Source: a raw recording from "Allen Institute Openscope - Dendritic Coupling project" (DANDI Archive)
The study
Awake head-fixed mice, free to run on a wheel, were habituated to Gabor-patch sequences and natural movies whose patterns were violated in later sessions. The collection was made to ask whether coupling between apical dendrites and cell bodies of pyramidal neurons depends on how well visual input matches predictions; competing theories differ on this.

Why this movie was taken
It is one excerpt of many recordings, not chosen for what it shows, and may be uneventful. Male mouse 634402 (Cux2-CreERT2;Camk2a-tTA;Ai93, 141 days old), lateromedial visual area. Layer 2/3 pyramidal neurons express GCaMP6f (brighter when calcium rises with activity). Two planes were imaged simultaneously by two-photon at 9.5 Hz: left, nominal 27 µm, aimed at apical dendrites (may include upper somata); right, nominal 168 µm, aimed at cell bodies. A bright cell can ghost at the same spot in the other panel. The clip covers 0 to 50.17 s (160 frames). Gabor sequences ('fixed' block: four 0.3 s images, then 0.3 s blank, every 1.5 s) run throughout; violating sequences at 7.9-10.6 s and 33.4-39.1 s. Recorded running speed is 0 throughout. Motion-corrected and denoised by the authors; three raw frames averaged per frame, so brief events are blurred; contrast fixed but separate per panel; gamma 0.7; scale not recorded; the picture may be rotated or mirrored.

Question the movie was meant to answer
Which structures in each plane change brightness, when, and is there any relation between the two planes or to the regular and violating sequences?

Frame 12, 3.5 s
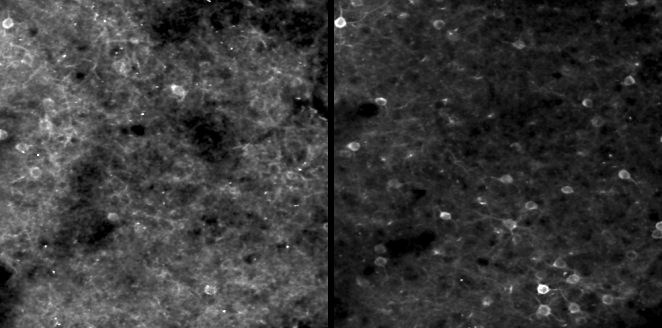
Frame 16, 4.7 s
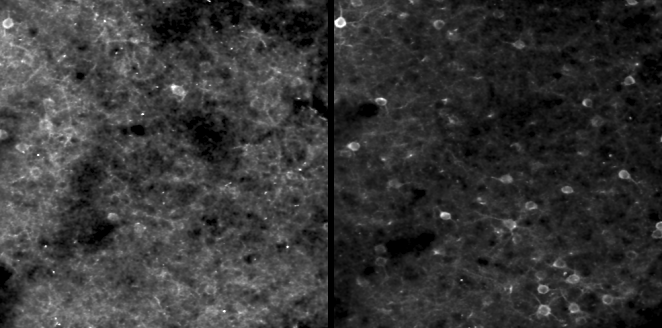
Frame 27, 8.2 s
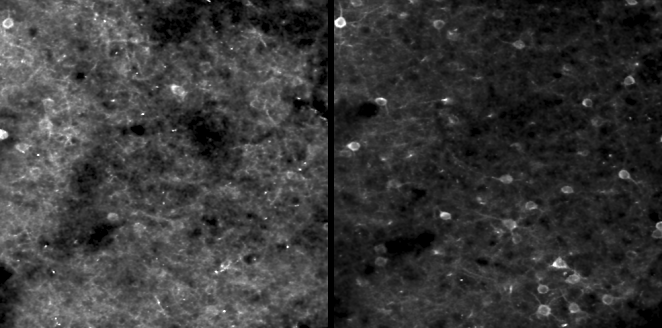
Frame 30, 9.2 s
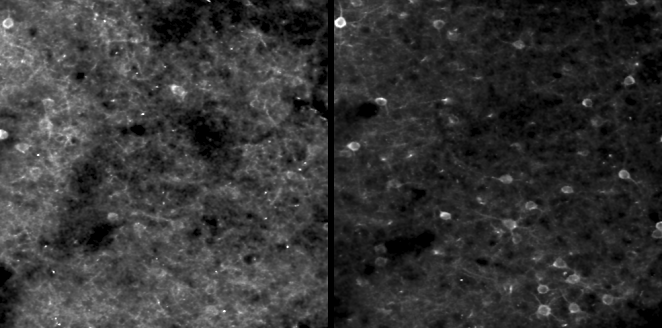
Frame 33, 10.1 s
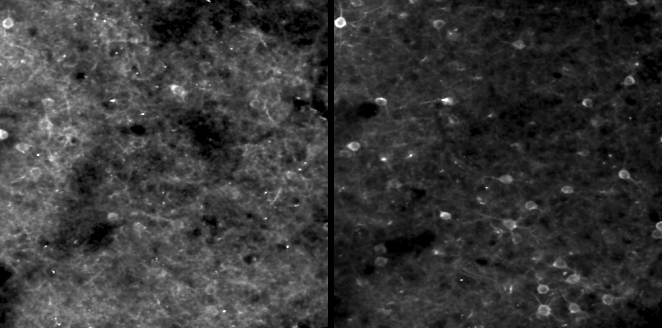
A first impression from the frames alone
A second sparse neuron appears locked to a different sequence phase, around the blank and first image. The sheets show the same soma filled at 3.5, 12.6, 19.9 and 24.3 s, and the notes add a 39.4 s burst. Modulo 1.5 s these fall at about 0.3-0.6 s, and successive intervals are near 9, 7.5, 4.5 and 15 s, all close to whole numbers of cycles. Weak rises at 33.4 and 35.0 s in a lower-cluster soma, if it is this cell, have the same phase. The cell lags the mid-right neuron by roughly 0.4 s, so the two would mark different parts of the sequence. With the inferred sequence start near phase 0.4 s, the burst could be a late response to the last image, a blank response, a first-image response or anticipation; 0.32 s frames cannot separate these.

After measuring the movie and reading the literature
One neuron fires at one sequence moment
One mouse visual-cortex neuron fired on only seven of about 33 repeats of a picture sequence, all seven times within about a tenth of a second of the moment the grey pause gives way to the first picture, and the movie cannot tell which of the two, if either, drives it.

The tests that would say what drives this cell (omitted sequences, grey replacement, raw frames with exact flip times) cannot be run on this clip, and the same cell did not repeat its phase in either other movie of this mouse. What can be tested is whether the bursts are real, from one cell, and locked to the sequence.

They are. A layer 2/3 soma in area LM roughly doubles in brightness four times (3.5, 12.6, 19.9, 24.6 s) and rises less at 33.4, 35.0 and 39.4 s, far above noise; neighbours do not follow it. All 7 of 7 fitted onsets lie within -0.05 to +0.11 s of the inferred first-image onset. The cell was picked by eye, so I corrected for selection: among 13 active cells, the chance that any is as well locked is 0.0003, and 0.0003-0.0006 under other thresholds. Without any fit, all seven windows of first brightening share one phase (chance 0.0007), and dropping saturated pixels changes nothing. Frame averaging limits precision to about 0.1 s but cannot create a 1.5 s rhythm: 108 pooled events show none. Two of 13 cells are locked at 1.5 s; one cell reaches the same threshold at 0.95 s in a fine scan.

The cell fires in only about 7 of 33 cycles. Locked cells also occur in 2 of 4 other Gabor movies, among them 2 of 7 cells in another mouse at 0.09-0.13 s after the first image; the empty natural-movie and blank-then-Gabor controls had too few active cells to count for much.

The joint onset is 0.07 s after the nominal first image. That suits a fast response to it, a response 0.3-0.4 s after the fourth image ends, or anticipation. Measurements against a plain first-image response: 3 of 7 onsets fit slightly before it, and small bursts fit 0.13 s earlier than large ones. Against anticipation, weakly: the probable same soma next day burst twice at 0.85 s, but with another block type. The lag to the mid-right neuron is 0.37 or 0.49 s depending on the fit. Denoising may shift onsets; this was not testable. The shallow-plane signal at this spot looks like a scaled ghost.

No paper on this dandiset was found. By caption, PMC10192216 plots sequence responses of single cells in the predecessor dataset; PMC10849505 reports V1 cells active about 300 ms into the grey gap or ramping before the next sequence. What remains new is one cell in one clip: a sound, ordinary example of sparse sequence-locked firing.

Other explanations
(1) Anticipation of A: not excluded; onsets near zero latency suit it, but event times are rounded to 0.1 s, three raw frames are averaged, the scan offset of the plane is unknown and the denoiser may spread onsets backwards (general knowledge, not tested). The next-day phase (0.85 s) does not suit it, but that rests on 2 bursts and the block type also changed from 'fixed' to 'rotate', so it is confounded. About 8%. (2) Chance alignment picked among many cells: family-wise p 0.0003-0.0006; under 3%. (3) Neighbour cells, crosstalk or saturation: 7 of 7 in this soma; same-spot shallow signal is a scaled copy (gain 0.16, r 0.94), taken as a deep-to-shallow ghost by inference; saturated pixels not needed. Under 2%. (4) Violation coding: 2 of 7 bursts fall in violating sequences, at their start, before the changed image; 0 in the first violation block; too few to test.

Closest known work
Nearest, PMC10192216 (opened): same mouse line and 1.5 s A-B-C-D-grey paradigm, single ROIs responding to the sequence and clear population onset and offset transients; differs in being another dataset with Gabor positions redrawn between days and no per-cell phase given in the passages read. PMC10849505 (opened): L2/3 V1, passive ABCD gratings; element-selective and grey-responsive cells, a group active about 300 ms after grey onset, and one ramping before the next sequence already at baseline; differs in area, gratings and an 800 ms gap. PMC10860604 (opened): same paradigm, violation selectivity. PMC7018721 (abstract): sparse, variable V1 neurons represent images reliably. Left as new: only this one LM cell and its phase.

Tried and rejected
Latency calibration from panel means at grey-to-Gabor and grey-to-movie onsets showed no evoked response, so pipeline delay is unmeasured. Left-plane correlation outside the ghost peaks at 0.48 against shifted-null maxima of 0.33-0.47: not convincing. Pooled events of all ROIs are not locked (R 0.08, 108 events), so the panel has no common 1.5 s rhythm. The cell at x 596, y 122 fits poorly (R2 0.63) and is not used. The 'SSE<2x' ranges in a check are not confidence intervals.

